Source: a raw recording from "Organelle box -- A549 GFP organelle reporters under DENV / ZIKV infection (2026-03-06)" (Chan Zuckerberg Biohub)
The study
Live human A549 lung adenocarcinoma cells, each well carrying one GFP-tagged organelle marker, were imaged on a spinning-disk confocal in two uninfected wells, one Dengue-infected well and one Zika-infected well. The collection allows organelles and cell shape to be compared across these conditions over time.

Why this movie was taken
It is one uninfected control field (well A6) of the PEX3 set, which has 17 control, 9 Dengue and 8 Zika fields. It was not chosen for what it shows and may be uneventful. Left: GFP-tagged PEX3, a peroxisome marker, as a maximum projection that may not span the whole cell depth; gamma 0.7, reduced in size, brightest parts can saturate. Right: label-free phase of the same field, one plane, reconstructed from brightfield. Scale 0.353 µm per pixel. Only 4 frames, at 0, 6, 12 and 18 h after the first; cells can move, divide or detach unseen between them. No virus was added to this well. Contrast is fixed across the set; bleaching, drift and focus are uncorrected. Fields of one well may overlap and are not independent replicates.

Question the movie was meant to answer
In uninfected cells, what do the PEX3 signal's distribution and brightness, and the cells' number, shape and arrangement, look like at each time point, and does anything change over 18 h?

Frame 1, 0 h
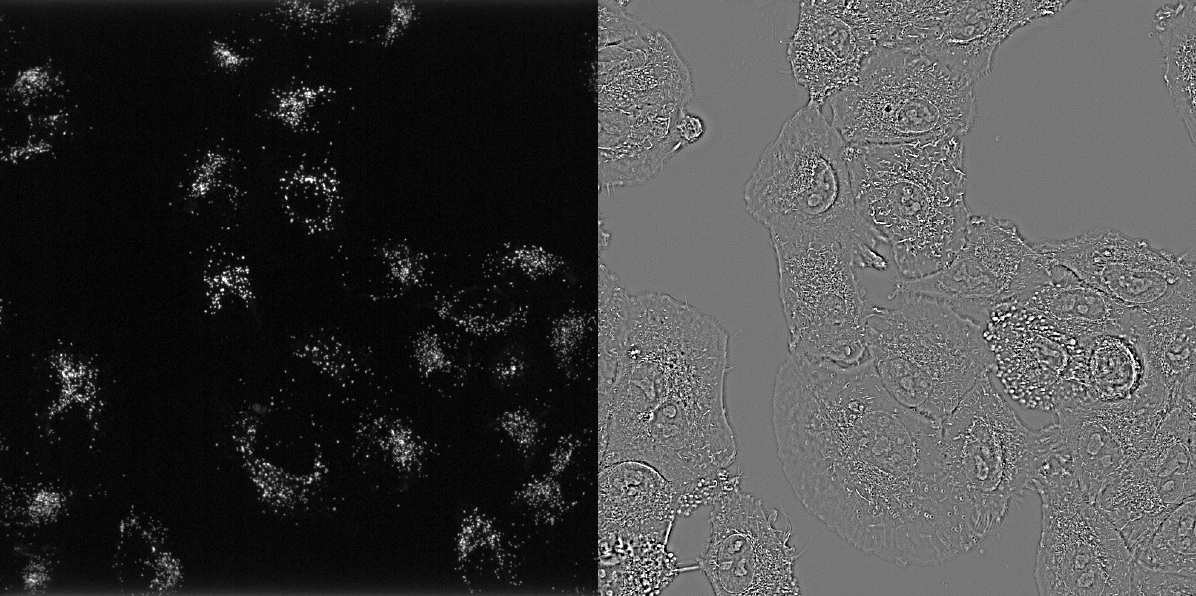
These are A549 lung adenocarcinoma cells growing as flat epithelial islands, and their peroxisomes are marked by GFP on PEX3. This membrane protein docks PEX19, which delivers newly made proteins to the peroxisomal membrane, so the signal reports where that membrane is, not how active the organelle is. Peroxisomes oxidise very-long-chain fatty acids, make ether lipids, break down hydrogen peroxide and carry MAVS for antiviral signalling. In other work Dengue and Zika capsids bind PEX19 and peroxisomes decline, although Zika capsid lowers their number even when it cannot bind PEX19 [PMC8874546]; this virus-free well gives a baseline for such a loss.

At 0 h the cells are subconfluent, leaving about a quarter of the substrate bare, and most are well spread with clear nuclei and broad lamellae. Each cell holds many discrete puncta with little diffuse signal, which suggests PEX3 is mostly membrane-bound. Peroxisomes usually crowd on one side of the nucleus, probably gathered by microtubule transport toward the centrosome, while some cells carry them in rings or arcs around a dark nucleus. One very large cell curves a broad crescent of them around a single nucleus about 25 µm across, so it is perhaps polyploid; a large left-hand cell has two nuclei.

Not every cell looks alike. Two cells, one on the right and one at lower left, are coarsely granular yet hold ordinary PEX3 clusters, so their granules need not mean death; lipid droplets or vacuoles are possible. The right-hand one lies next to a rounded cell with few, clustered puncta, which could be stressed, dying or near division; one frame cannot decide.

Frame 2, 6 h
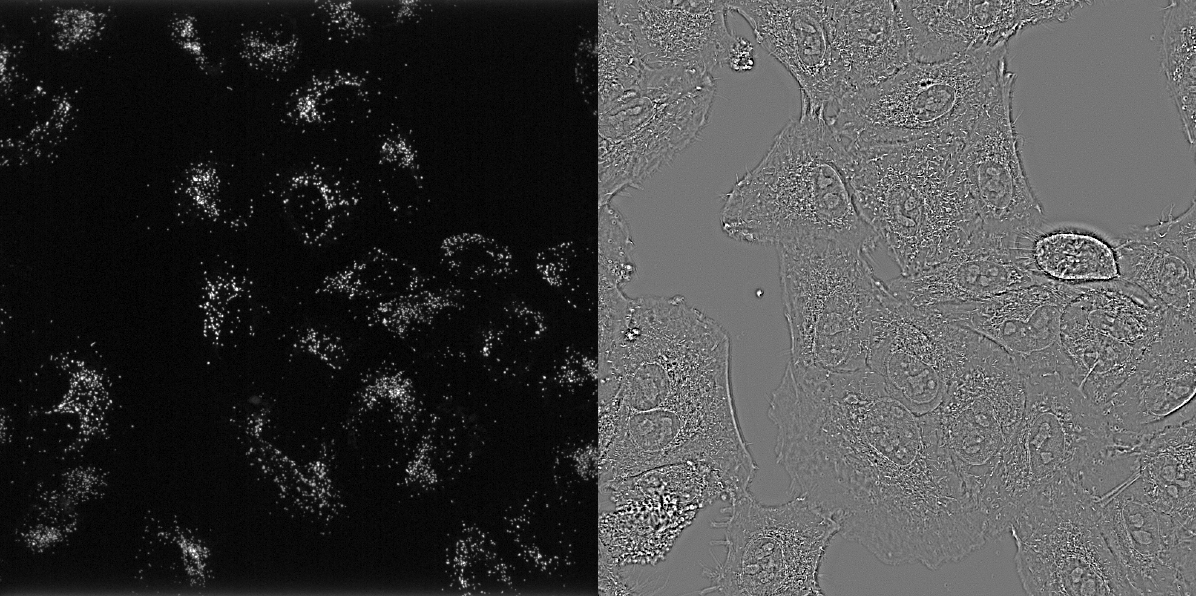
The islands are closing ranks as a growing epithelial culture would. Lamellae now cover more of the substrate, cutting the bare share from about 27% to 18%, and the small spread cell at the lower edge touches the very large cell across what was open ground. The lead cell of the upper column pushes a broad lamella into the left-hand gap, with its peroxisomes between nucleus and leading side. More nuclei and PEX3 clusters are in view, including an extra cell beside the upper column, but division and migration into the field cannot be told apart across a 6 h gap.

The peroxisomes keep their discrete punctate form with no loss of brightness, while their layout follows each cell's shape. In the very large cell the crescent has become an oblique band beside the nucleus, probably as microtubules and nucleus reposition.

The right-hand granular cell and its rounded neighbour are no longer recognisable; they may have spread, moved or detached. The lower-left granular cell remains, still with a punctate PEX3 cluster. Above the former pair, a compact, refractile cell with fine fibres at its edge now carries puncta in an arc around a cleared centre. It is probably rounding for mitosis, when peroxisomes are excluded from the spindle region, though retraction alone could look similar and its link to either earlier cell is uncertain. Its many separate puncta show that its peroxisomes persist.

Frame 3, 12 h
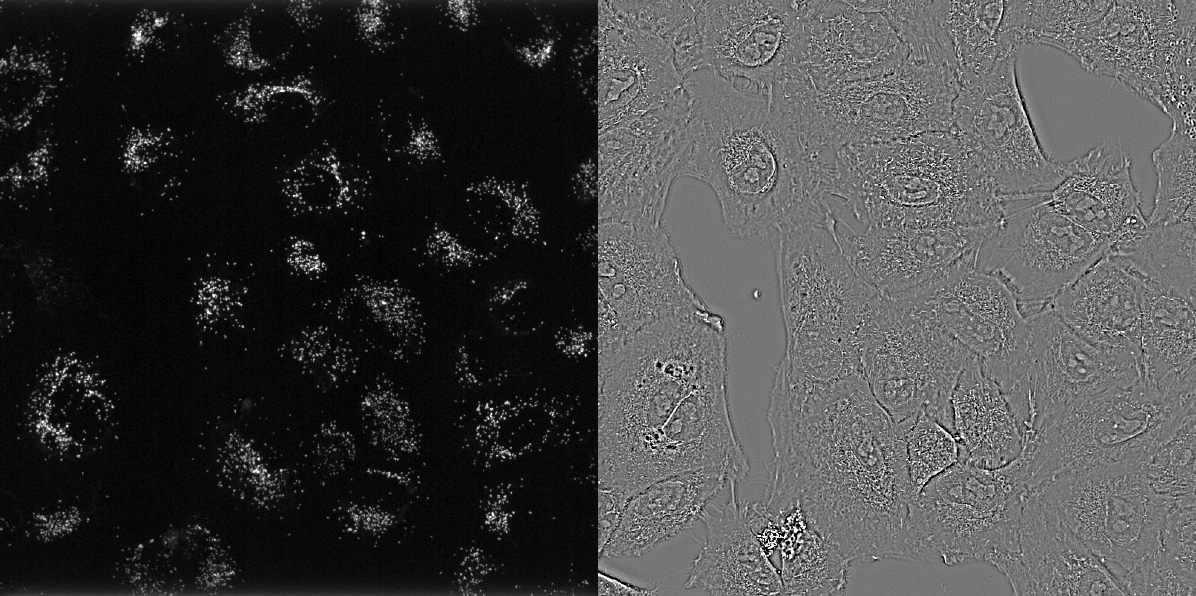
The culture is closing toward a continuous sheet, with bare substrate down from about 18% to 8%. Migration does part of this: the lead cell of the upper column appears to have moved its nucleus nearly 30 µm into the upper left gap and now bridges two islands. Its peroxisomes still crowd the side of the nucleus facing the gap, and flat lamella fills the place its nucleus left. Its neighbours have spread too, leaving a left-hand cleft and a smaller bare pocket at upper right. More nuclei and PEX3 clusters are in view, probably from both growth and migration.

The compact, refractile cell is gone. Two contacting, spread cells now lie near its place, each with its own peroxisome cluster. They could be daughters sharing its peroxisomes, which would favour mitosis over retraction, but the division went unseen. Lower down, two compact, sharply bordered neighbours have peroxisomes scattered through them rather than gathered at the nucleus; they could be another recent pair or cells being squeezed.

Peroxisomes stay punctate and individual puncta are no dimmer, so their layout changes more than their brightness. In the large binucleate left-hand cell they now largely encircle the nuclear region instead of crowding one side, while the cell above it has only very faint puncta. The lower-left granular cell is no longer where it was, and coarse granular material lies about 50 µm away among the lower-edge cells, with punctate and partly hazy PEX3 signal nearby. It may be that cell after moving, or remains taken up by its neighbours.

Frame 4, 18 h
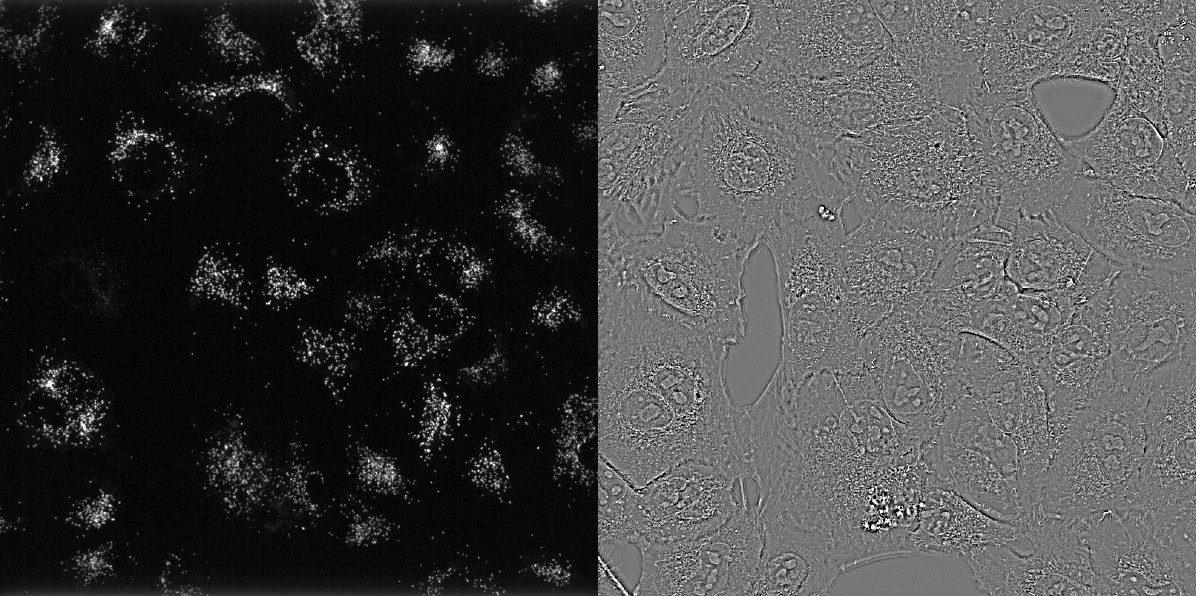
The epithelium is almost confluent, as its cells spread into the last bare substrate, of which only 2-3% remains. The long left-hand cleft is now a short slit and the upper right pocket a small, smooth-edged triangle, probably bordered by taut cell edges; the lower-edge gap remains. Small nuclei and curved borders now crowd the right-centre, where growth and migration are probably packing cells together. The two compact neighbours lower down are no longer distinct, having perhaps flattened into the sheet.

Peroxisomes remain numerous and punctate, and individual puncta are as bright as before. Those of the upper left bridging cell have spread from a one-sided cluster into an uneven ring, still densest on the same side. Its nucleus has rounded and its distinct nucleoli have given way to coarse, granular texture, so it may be condensing chromosomes for division, although a focus change could contribute. An upper right cell draws its peroxisomes into a tighter juxtanuclear focus, probably near the centrosome. One left-hand cell stays very dim, with roughly a tenth of the PEX3 signal of its bright binucleate neighbour, suggesting lasting differences in tagged PEX3 level.

The granular material persists, now nearly 40 µm farther along and again near punctate and hazy PEX3 signal. It may be the contents of a moving live cell, or debris carried or engulfed by neighbours; nothing shows a cell dying there. This control shows rearrangement without visible peroxisome loss.

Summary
PEX3 anchors the machinery that inserts membrane proteins into peroxisomes, so its GFP tag maps the peroxisomal membrane, and microtubules and motors probably set the layout. At 0 h these A549 cells form spread islands beside bare substrate, with separate puncta beside or around each nucleus. By 6 h lamellae have extended, a small cell meets the very large one, and a compact, refractile cell, probably in mitosis, retains its peroxisomes. By 12 h that cell has gone and two spread cells lie near its place, suggesting an unseen division, while the lead cell of the upper column appears to have moved nearly 30 µm to bridge the upper left gap. By 18 h the sheet is nearly confluent, leaving only small gaps. Probably both growth and migration filled the field. Peroxisomes stay numerous and punctate, but their layout changes: the left-hand binucleate cell's cluster largely surrounds its nuclear region by 12 h, and the bridging cell's spreads into an uneven ring by 18 h, when its nucleus looks possibly pre-mitotic.

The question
The movie answers this in good part. PEX3 signal is punctate and mainly perinuclear in all four frames. Median punctum brightness is unchanged over 18 h; layout varies between cells and over time. Bare substrate falls from about 27% to 18%, 8% and 2-3%, while nuclei rise by eye from about 28 to about 42. Detected puncta rise from about 1,500 to 2,300, roughly in step with nuclei, so there is no sign of loss per cell. The cells change from islands with free edges (0 and 6 h) to a more continuous sheet (12 h) and near-confluence (18 h), and the right-centre becomes crowded. The 0 and 18 h frames show this best. Divisions, deaths and entries went unseen; crowded puncta merge and the full cell depth may be missing, so true peroxisome number per cell remains unmeasured. Two other control fields also gained puncta and lost bare substrate without lasting dimming, but a few fields cannot represent all controls.

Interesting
First, peroxisomes switch between one-sided clusters and perinuclear rings, and at 12 h those of an upper-column cell line a curved band beside its nucleus, still band-like at 18 h. This could reflect microtubule reorganisation, or approaching mitosis in the bridging cell. The layout change is clear, its cause a guess; faster imaging with tubulin and DNA labels and nocodazole would test it.

Second, one left-hand cell has roughly a tenth of its bright neighbour's PEX3 signal at 12 and 18 h. It may express little tagged PEX3 or have few peroxisomes, or hold them outside the imaged depth. The difference is clear; PMP70 and catalase staining with full z-stacks would separate these.

Third, a coarsely granular cell at lower left at 0 and 6 h is no longer there at 12 h, when granular material lies about 50 µm away among lower-edge cells, and by 18 h it lies nearly 40 µm farther along. Punctate and hazy PEX3-channel signal accompanies it throughout, so a live granular cell may be moving; engulfed remains are the alternative, and the haze could be autofluorescence. Frequent imaging with death, lipid and lysosome dyes would test this.

